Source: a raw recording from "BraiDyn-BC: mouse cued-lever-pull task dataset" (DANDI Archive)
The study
25 water-restricted, head-fixed mice were imaged over 15 sessions while learning to pull a lever with the right forelimb within 1 s of a tone and hold it for a water drop. The collection was made to relate cortex-wide activity to movement and learning.

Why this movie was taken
One of many routine recordings, not chosen for its content. Awake female VG1-GC#129 (VGluT1-Cre::Ai162, 164 days old), training day 7. GCaMP6s in excitatory neurons reports population calcium, imaged through intact skull. Olfactory bulbs top, visual cortex bottom, left hemisphere left. Left panel: blue-excited fluorescence, fixed contrast. Right panel: blue minus violet dF/F against each pixel's 25th percentile in this clip, -9.3% (black) to +25.8% (white), brighter = more active; some vessel signal may remain. Each frame averages 9 raw frames (about 0.3 s), blurring fast events; 0 to 59.4 s; scale not recorded. Tones (0.2 s, all missed, no water): 3.9, 8.3, 13.1, 17.2, 22.0, 26.7, 39.5, 43.9, 48.6, 53.2, 57.4 s. Lever pulled: 29.7-32.2, 32.9-33.7, 34.1-34.3, 34.9, 35.5 s. Lick contact: 11.6 s. Load-sensor body movement (session average 1): 2.0 s means 3.0, 2.2, 1.5 over 30-36 s; 0.3-0.9 otherwise.

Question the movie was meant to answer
Does activity across dorsal cortex change around tones, lever pulls or body movement, and if so where and when?

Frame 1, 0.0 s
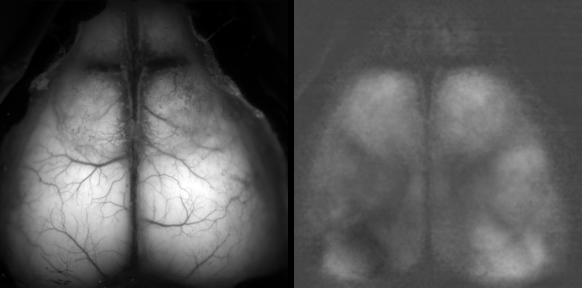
The excitatory neurons of the dorsal cortex are being read out as a population. Cells with a history of VGluT1 expression carry GCaMP6s, which brightens when spiking and synaptic input let calcium in, so each pixel sums many cell bodies, dendrites and axons. The view runs from the olfactory bulbs through frontal and motor cortex to somatosensory, midline retrosplenial and posterior visual areas. These areas are linked by corticocortical, callosal and thalamic loops, and in other mouse studies movement and arousal drive much of their shared activity. The recording asks whether tones, right-forelimb pulls (expected to engage left motor and forelimb sensory cortex most) or body movement change this pattern.

Before the first tone, with little body movement and no pull, the cortex is already active in patches. Frontal-motor cortex on both sides is moderately above its own low baseline, as are the posterolateral visual areas, while central parietal cortex sits close to it. Symmetrical frontal signal fits callosally coupled spontaneous activity. The hemispheres differ farther back: lateral sensory cortex is more active on the right, and a strip beside the left visual patch dips slightly below baseline. This is probably ongoing quiet-wakefulness activity, though one frame cannot show whether it is rising or decaying, and residual blood signal could contribute.

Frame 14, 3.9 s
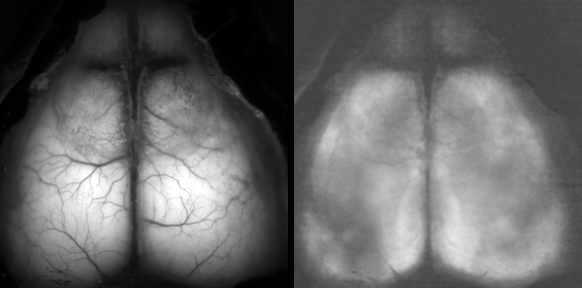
Excitatory activity passes from local, shifting patches through a brief posterior burst into a state that engages nearly the whole dorsal cortex, and the rise starts before the tone. The visual patches fade at 0.6 s and partly return at 1.2 s, mainly on the right, while matching medial parietal or hindlimb-trunk sensory areas sit near baseline until 1.8 s. At 2.1 s visual, retrosplenial and medial frontal cortex surge together on both sides, visual cortex to about 18% above its own low baseline. Within 0.6-0.9 s visual cortex falls back to or below baseline as the hindlimb-trunk areas and frontal-motor cortex become strongly active, so the two sets of areas trade places. The anterolateral margins strengthen by 3.3 s; by 3.9 s retrosplenial cortex is among the most active regions and visual cortex is recovering, faster on the right.

Because the increase is under way more than a second before the 3.9 s tone, the tone cannot have triggered it. There is no pull, and load-sensor movement is low. The bilateral symmetry suggests callosal coupling plus a shared thalamic or neuromodulatory drive, probably a spontaneous arousal shift or small face movements the sensor misses. Faint vessel outlines show that blood signal contributes somewhat.

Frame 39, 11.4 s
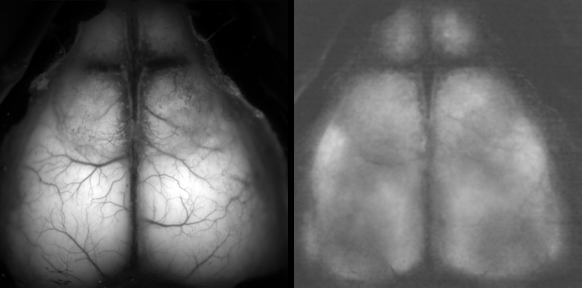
Visual cortex switches on and off several times while the lateral, probably face and whisker, sensory areas stay engaged. Visual cortex surges on both sides at 4.2 s, 0.3 s after the tone, but it had been climbing since 3.3 s, so the tone is not its only cause. It stays strong, more so on the left, until 5.1 s and sinks slightly below baseline by 7.5-7.8 s, next to active retrosplenial cortex. At 8.1 s it rebounds with parietal and retrosplenial cortex, in a frame that began before the 8.3 s tone, and by 9.0 s it is back at baseline. Medial frontal cortex peaks at 9.3-9.6 s as visual cortex bottoms out; by 10.5 s visual cortex has recovered, medial parietal cortex is strong and anterolateral frontal cortex weak. No distinct tone-locked response stands out, though the sampling could miss a brief one.

The olfactory bulbs climb slowly from about 5 s to 8-10% above baseline, possibly as mitral and tufted cells respond to changed sniffing, though blood signal could contribute. By 11.4 s frontal-motor and anterolateral sensory cortex have rebounded, a rise that began about 0.8 s before the 11.6 s lick. Orofacial movement or its preparation is a plausible cause, but similar lateral activity occurred earlier without lick contact.

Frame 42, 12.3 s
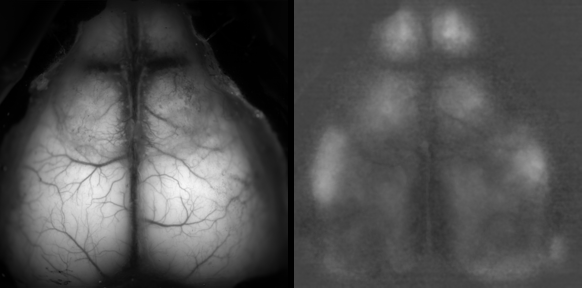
A brief frontal surge coincides with the lick, after which the cortex-wide active state collapses within about 0.6 s. Frontal-motor cortex on both sides, strongest on the right, peaks at 11.7 s, the frame nearest the 11.6 s lick. In other mouse studies anterolateral motor cortex helps plan and drive licking, so this link is plausible, but a single lick within an already rising state cannot establish it.

By 12.0 s activity is falling across frontal, parietal and retrosplenial cortex. By 12.3 s retrosplenial cortex is slightly below baseline, with frontal cortex only moderately active. GCaMP6s clears slowly, so such a steep drop suggests that shared drive and firing fell abruptly. The lateral, probably face or whisker, sensory areas stay active as sharply bounded patches, and the olfactory bulbs remain raised. Continued whisking, mouth contact or sniffing could sustain them. The decline precedes the 13.1 s tone, so that tone did not cause it.

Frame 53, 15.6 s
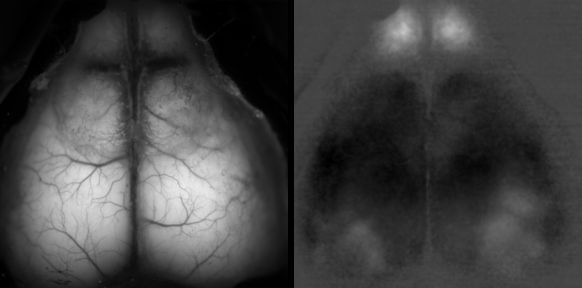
Excitatory activity swings from one brief cortex-wide burst into the deepest low state so far. Visual cortex rises on both sides by 12.9 s, before the 13.1 s tone, so the tone did not start that increase. Medial parietal or hindlimb-trunk sensory areas meanwhile sink, and at 13.5 s the pattern remains regional. At 13.8 s frontal, retrosplenial, lateral sensory and visual areas are up together, with the medial sensory areas lagging. This follows the tone by about 0.7 s, late for a direct auditory response. An arousal or orienting reaction is possible, but a similar surge came before the first tone.

By 14.4 s the burst has faded, and by 15.0 s frontal and lateral cortex are well below baseline. At 15.6 s the sensory areas are lower still, while patches of visual cortex stay relatively active. Shared drive probably withdrew, though delayed blood inflow could deepen the dip. The load sensor averages 0.9 over 14-16 s, its highest value so far, so this low may accompany a small movement rather than stillness. The olfactory bulbs peak at about 17% above baseline at 15.0 s, showing that they are not following the cortical swing; faster sniffing during that movement could raise them.

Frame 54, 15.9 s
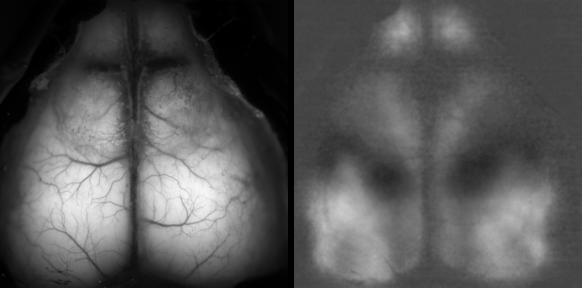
Excitatory activity rebounds from the deep low in a single 0.3 s step, led by visual cortex. The visual patches that had stayed relatively active at 15.6 s now expand into strong signal across the posterolateral cortex of both hemispheres. It is brightest around a weaker centre, perhaps higher visual areas outpacing primary visual cortex, and on the left a tongue reaches forward toward lateral sensory cortex. Medial frontal-motor strips and retrosplenial cortex rise more modestly, while the medial parietal or hindlimb-trunk areas and a band of lateral sensory cortex remain below baseline.

No tone, lick or pull falls here, so the surge may be internally generated: a pause in firing giving way to renewed activity, shared through callosal and thalamic links. The load sensor is above its earlier quiet level over 14-16 s, however, so a small body movement, an eye movement or an arousal shift could also recruit visual areas first. So fast a reversal weakens blood inflow as the main cause of the preceding dip. The olfactory bulbs ease slightly, again moving independently of cortex.

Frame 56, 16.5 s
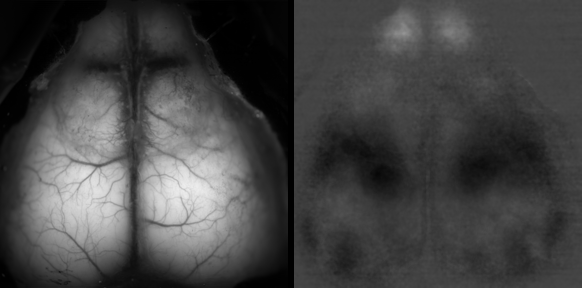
The cortex-wide rebound lasts only about half a second before excitatory activity collapses again, with visual cortex weakening first. By 16.2 s the posterolateral visual areas have begun to fade on both sides, while medial frontal-motor and retrosplenial cortex hold their modest rise. Between 16.2 and 16.5 s all of these areas fall together to near baseline. The weaker centre of each visual patch, probably primary visual cortex, drops below it, and the low zone in medial parietal and lateral sensory cortex deepens and spreads.

The two lows, at 15.6 and 16.5 s, bracket one brief burst. Shared corticothalamic drive may be waxing and waning, but one cycle cannot prove a rhythm, and the raised load-sensor reading over 14-16 s means the first low was not plain quiet wakefulness. Medial frontal signal loses about 6% of baseline fluorescence in 0.3 s. That is steep for GCaMP6s, whose signals take 0.36-0.65 s to halve in Thy1 mice (PMC4177405), so firing probably stopped abruptly on both sides, with blood signal perhaps steepening the fall. No tone, lick or pull falls here. The olfactory bulbs decline only gradually and stay raised, which argues against an overall lighting change.

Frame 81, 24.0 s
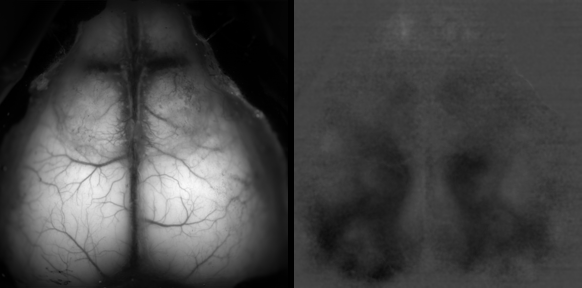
Shared excitatory drive withdraws almost completely, returns in short bursts, then fails again before frontal cortex recovers alone. Most of the cortex is already well below baseline by 16.8 s, before the 17.2 s tone, so the tone did not cause this collapse. By 17.7 s nearly the whole dorsal cortex is in the deepest low so far, sparing the anterolateral frontal margin, while the olfactory bulbs stay raised. The low is probably a pause in firing, with some blood contribution.

At 18.6 s visual, retrosplenial and medial frontal cortex come back together; visual cortex drops out again by 19.2 s, flickers on at 19.5 s, and by 21.3 s posterior cortex is in a second deep low. Left somatosensory patches are active at 20.4-20.7 s without a right counterpart of similar strength. The bulbs are close to baseline by 18.9 s, perhaps as sniffing eased.

Anterolateral frontal-motor cortex is slightly raised at 21.0-21.9 s, before the 22.0 s tone, and becomes strongly active on both sides at 22.8 s while posterior cortex stays low; it has faded by 24.0 s. Orofacial preparation or a tone-boosted response is possible, but the early start and the absence of a lick or pull argue against the tone as the sole cause.

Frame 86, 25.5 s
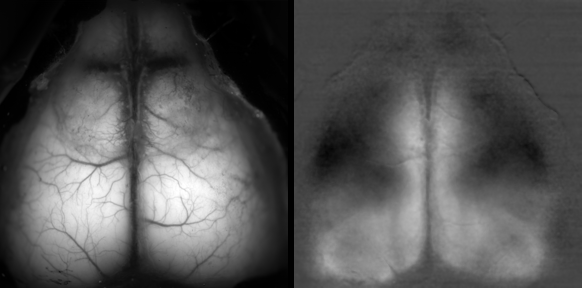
Excitatory activity returns from another cortex-wide low through a midline-posterior network, while lateral sensorimotor cortex goes quieter. Most of the cortex dips at 24.3 s, and visual cortex sinks further at 24.6 s, most on the left. By 24.9 s retrosplenial and medial frontal-motor cortex rise together on both sides. Right visual cortex follows strongly by 25.2 s and the left catches up by 25.5 s, as anterolateral sensory and adjacent motor areas drop well below baseline.

Retrosplenial, medial frontal and visual areas are interconnected, and other mouse work describes a similar medial network opposing lateral somatomotor cortex. Here, drive has probably shifted toward that network, perhaps while the face and whiskers are still. The left visual lag is long for callosal conduction alone, so each side may also be leaving its low separately. No pull or lick occurs and the 26.7 s tone is still ahead, favouring internal generation, though an eye movement is possible. The olfactory bulbs slip slightly below baseline, and vessel outlines suggest some blood or motion contribution.

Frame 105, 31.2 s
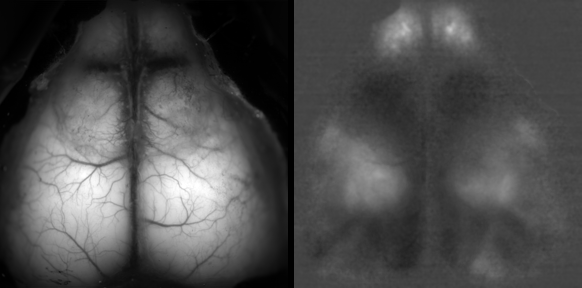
Cortical drive shifts from the midline-posterior network to limb and trunk sensory cortex as the mouse starts pulling and moving. Retrosplenial and visual cortex burst at 25.8, 26.7 and 27.3 s with dips between; the first burst precedes the 26.7 s tone and activity dips at 27.0 s, so the tone did not start the series. By 27.9 s retrosplenial cortex has faded while frontal and anterolateral areas are active. Visual cortex flashes once more at 28.5 s, lasting longest on the left, and by 29.4 s most of the cortex is near baseline.

At 29.7 s, the frame in which the pull begins, matching patches of somatosensory cortex appear on both sides and are fully developed by 30.0-30.3 s. They persist at 31.2 s, concentrated farther back, with limb areas about 1.4 times stronger on the left. Touch and proprioceptive feedback from bracing limbs and trunk probably drives both hemispheres, with the right-forelimb pull perhaps favouring the left; preparatory drive could contribute, since 0.3 s frames cannot order signal and pull onset. The olfactory bulbs brighten strongly, possibly through faster sniffing. Frontal-motor cortex instead falls below baseline; bright midline vessels at 30.3 s warn that blood or brain motion may mask its firing.

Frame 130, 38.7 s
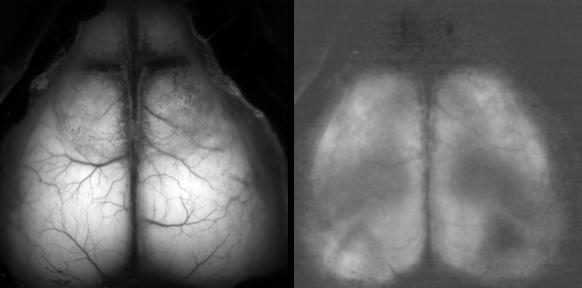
Limb and trunk sensory drive persists through the pulling bout, then gives way to a cortex-wide active state once movement stops. The hindlimb-trunk patches are strongest at 32.4-33.6 s, after load-sensor movement has passed its peak, weaken from 34.5 s, shrink to small medial spots by 36.3 s and are gone by 37.5 s. They follow the bout as a whole rather than the size of movement from moment to moment, which fits sustained feedback from bracing and posture. Near symmetry at 33.6 s, during a pull, weakens the case for a specific right-forelimb signal. The olfactory bulbs dip to baseline at 32.7 s, between two pulls, and recover, while the sensory patches hold.

Visual cortex recovers before pulling ends and is strong at 36.3 s, especially on the left. Anterolateral frontal cortex rises next, then retrosplenial cortex by 37.5 s. Visual cortex drops below baseline at 38.1 s while frontal cortex stays raised; at 38.7 s most of the cortex is active together, with the sensory areas and right visual centre lagging. The 39.5 s tone is still ahead, so lingering arousal or unmeasured face movement is likelier. The bulbs flip from raised to below baseline between 34.8 and 36.3 s, perhaps as sniffing slowed, though delayed blood flow after movement could contribute here and to the frontal rebound.

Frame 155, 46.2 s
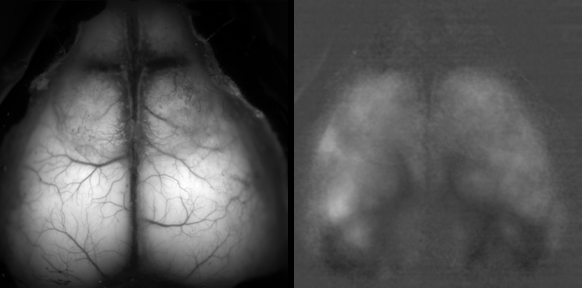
Excitatory drive keeps redistributing between lateral sensory, visual and frontal networks, without the sustained limb and trunk pattern of the pulling bout. At 39.9-40.5 s, 0.4-1.0 s after a tone, lateral, probably whisker or face, sensory cortex and medial frontal-motor cortex rise together on both sides, as visual cortex weakens. A whisker or orienting movement could explain this, but lateral cortex was already active before the tone. Visual patches return by 41.1 s, mainly on the left, and flash on both sides at 42.0 and 42.9 s within a moderately active cortex.

Anterolateral frontal-motor cortex climbs from 43.2 s, before the 43.9 s tone, and is strongly raised at 43.8 s while posterior lateral sensory and much of visual cortex are low. This opposition largely persists at 45.0 s, so the tone did not start it. By 46.2 s lateral sensory cortex has rebounded, most sharply on the left, and visual cortex is near or slightly below baseline. With no pull or lick and little body movement, spontaneous switching or unmeasured face movement fits best; brief tone responses could be hidden.

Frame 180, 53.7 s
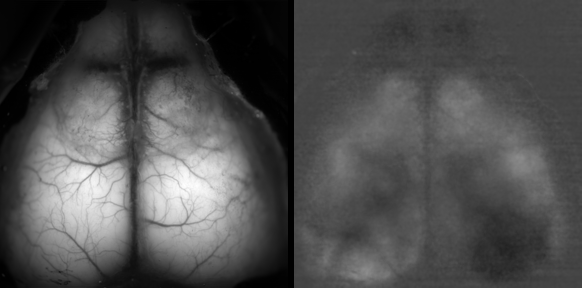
The cortex appears to replay the pulling-bout sequence in shorter form, with no lever pull. By 47.4 s somatosensory cortex is strongly active on both sides, stronger on the right by 47.7 s, joined by visual patches, as the olfactory bulbs rise and anterolateral frontal cortex sinks. By 48.6 s, at the tone, the sensory signal has shrunk toward medial, probably hindlimb-trunk, areas. The bulbs then flip below baseline by 49.8 s. A brief postural adjustment or whisking with sniffing is likely: the load sensor rises only modestly, from 0.4 to 0.6-0.8 over 46-50 s. The return of the pattern without a pull shows it is not specific to pulling.

Visual cortex surges next, mainly on the left, where it climbs from 50.1 s and exceeds the display range in places from 51.0 to 52.5 s. Predominantly right-eye input or uneven spontaneous drive could explain the asymmetry. By 52.5 s frontal and retrosplenial cortex have joined, sparing limb sensory areas. The left visual signal drops from 52.8 s, before the 53.2 s tone, so the tone did not start the collapse that is complete by 53.7 s, with right visual cortex below baseline.

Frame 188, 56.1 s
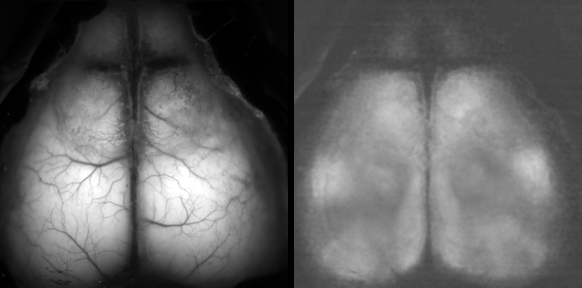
Excitatory activity passes from a one-sided visual state to a nearly symmetrical state spanning most of the dorsal cortex. Left posterior visual cortex ignites first, as a compact patch at 54.0 s while its right counterpart is still below baseline. The right recovers to moderate activity by 54.6 s, but the left stays much stronger through 55.8 s. GCaMP6s decay alone is unlikely to hold it so high for over a second, so local firing probably continued, driven by right-eye input or by recurrent visual and thalamic circuits; callosal coupling evidently does not force the two sides to match.

Frontal-motor and retrosplenial cortex build gradually from 54.6 s. By 56.1 s they step up together with lateral, probably whisker or face, sensory cortex on both sides, while the left visual excess collapses. The olfactory bulbs recover to slightly above baseline, so renewed whisking and sniffing with arousal is plausible. No pull or lick occurs, and the 57.4 s tone is still ahead; the 53.2 s tone is nearly 3 s past, too remote for a direct response.

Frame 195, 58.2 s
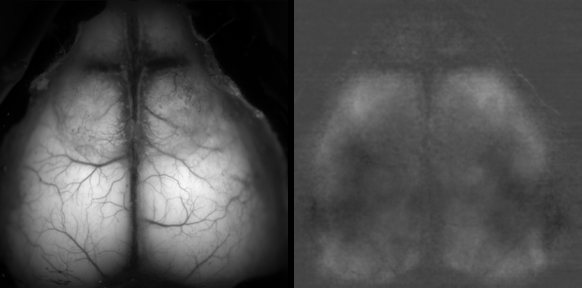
Excitatory activity passes from whisker or face sensory cortex to a posterior burst, then retreats to the anterolateral frontal margin. The lateral sensory patches peak on both sides at 56.4 s, while visual cortex weakens, and ease by 56.7 s as small posterior visual patches strengthen. At 57.0 s visual cortex and adjacent posterolateral areas surge together on both sides, before the 57.4 s tone, so the tone did not cause it; medial frontal cortex stays high throughout. A whisk or eye movement, or internally generated corticothalamic drive, could start the burst. The near symmetry contrasts with the left-sided event at 54.0 s.

By 57.6 s the burst has faded. At 57.9 s matching, probably forelimb or mouth, sensory patches dip slightly below baseline, while visual cortex stays raised. Anterolateral frontal cortex strengthens then and forms a bilateral arc by 58.2 s, 0.8 s after the tone, as visual cortex weakens. This resembles 22.8 s, at the same delay after a tone, perhaps reflecting orofacial preparation or an orienting response. But there the frontal rise began before the tone, a similar arc appeared at 43.8 s before a tone and at 36.9 s with none nearby, and no pull or lick occurs, so a tone link is unlikely.

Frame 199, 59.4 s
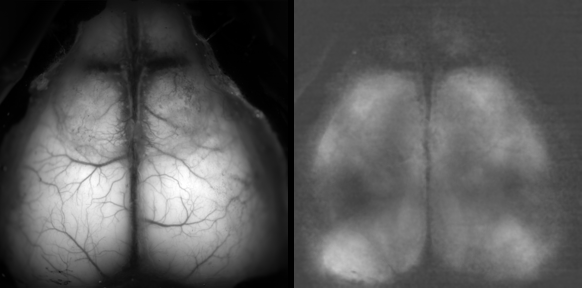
Excitatory drive in visual cortex now switches on and off while frontal and anterolateral areas stay engaged. At 58.5 s visual cortex surges on both sides, strongest on the left, and frontal and retrosplenial activity rises with it. Limb and trunk sensory cortex sinks to about baseline by 58.8 s, lowest on the left. At 59.1 s visual cortex has fallen close to baseline, while retrosplenial cortex stands out as paired strips. At 59.4 s the visual patches return, again left-biased, and the limb areas partly recover.

The visual bursts here are about 0.9 s apart, but across the recording their spacing ranges from 0.6 to several seconds, so a fixed thalamocortical rhythm is not supported; irregular shared drive or repeated eye movements fit better. Retrosplenial cortex staying high through the visual trough shows that these areas can uncouple. The 57.4 s tone is 1.1 s before the first surge, with no pull following.

Across the minute, the clearest movement correlate was limb sensory cortex standing well above frontal-motor cortex, which happened only around the pulling bout and at 47-49 s; limb sensory signal alone was as high near 3 and 8-10 s with little movement. No consistent tone response emerged, and pull-specific signals could not be separated from movement.

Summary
Excitatory neurons across the dorsal cortex work as coupled regional networks, probably coordinated by callosal, corticocortical and thalamic links and by arousal. GCaMP6s reports their pooled calcium, and the pattern kept reorganizing throughout the minute. A posterior burst (2.1 s) led into a nearly cortex-wide active state by 3.9 s, within which visual cortex switched on and off. Frontal cortex surged near the lick (11.7 s), then activity collapsed. Deep lows at 15.0-15.6, 17.1-18.0 and 21.3 s, with brief visual and midline bursts between them, suggest pauses in shared firing; the first came with slightly raised body movement. At 25.5 s retrosplenial, medial frontal and visual cortex were active while lateral sensorimotor cortex was low. During pulling and body movement, limb and trunk sensory cortex was active on both sides from 29.7 s, shrank by 36.3 s and was quiet by 37.5 s. A similar pattern returned without a pull at 47.4 s. Left visual cortex then dominated from 50.4 to 55.8 s, and the clip ended with left-biased visual bursts at 58.5 and 59.4 s.

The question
Partly. Activity changes most consistently around body movement. Limb and trunk sensory cortex rises on both sides in the frame in which pulling begins (29.7 s), stays high to 34 s and is gone by 37.5 s, while frontal-motor cortex sits slightly below baseline. This contrast, limb sensory above frontal by more than 5%, occurs only then and at 47.1-49.2 s, when the load sensor rose modestly; it also follows body movement in two later sessions of this mouse. Limb sensory signal alone is not specific, being higher at 3 and 8-10 s with little movement. The frontal dip could be partly blood signal, since hemodynamic changes in wide-field imaging can rival sensor signals (PMC12119086). Pulls overlap the only strong body movement, so their effects cannot be separated; the left limb areas were about 1.4 times stronger early in the first pull, but near symmetry at 33.6 s and the recurrence at 47.4 s argue against a purely pull-specific signal. Tones show no consistent response: averaged changes stay within what shifted tone times give, and the 17.7 s low, the 22.8 s frontal activity and the 53.7 s collapse all began before their tones. A frontal response averaging below about 3%, or any much briefer than 0.3 s, would be missed, and with every tone missed, successful trials cannot be judged.

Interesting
1. The olfactory bulbs vary independently of cortex overall. They peak at 15.0 s, during a cortical low, and again at 31.2 and 47.7 s. All three peaks fall in or beside windows of raised body movement, and in two later sessions of this mouse the bulbs also follow movement; but they were raised at 6-12 s with little movement too, and undershoot at 36.3 and 50.4 s. Sniffing may drive this. The dissociation is fairly certain, the cause is not, and blood flow could contribute. Nasal airflow recording and naris block would test it.

2. The visual areas of the two hemispheres can uncouple. Left visual cortex stayed stronger than the right from 50.4 to 55.8 s, and surged alone at 54.0 s; left-right coupling is weaker here than in any other region measured. Right-eye input or local recurrent firing could explain it. The asymmetry is clear, its origin unknown. Eye tracking, recordings in darkness and callosal silencing would help.

3. A midline-posterior network opposes lateral sensorimotor cortex (25.5 s), perhaps marking a still, internally driven state. A similar pattern appears in a later session of this mouse just before a pull, so it recurs, but its meaning is less certain, since blood signal may contribute. Face video and pupil measurements across sessions, with stronger hemodynamic correction, could test whether it marks facial stillness.

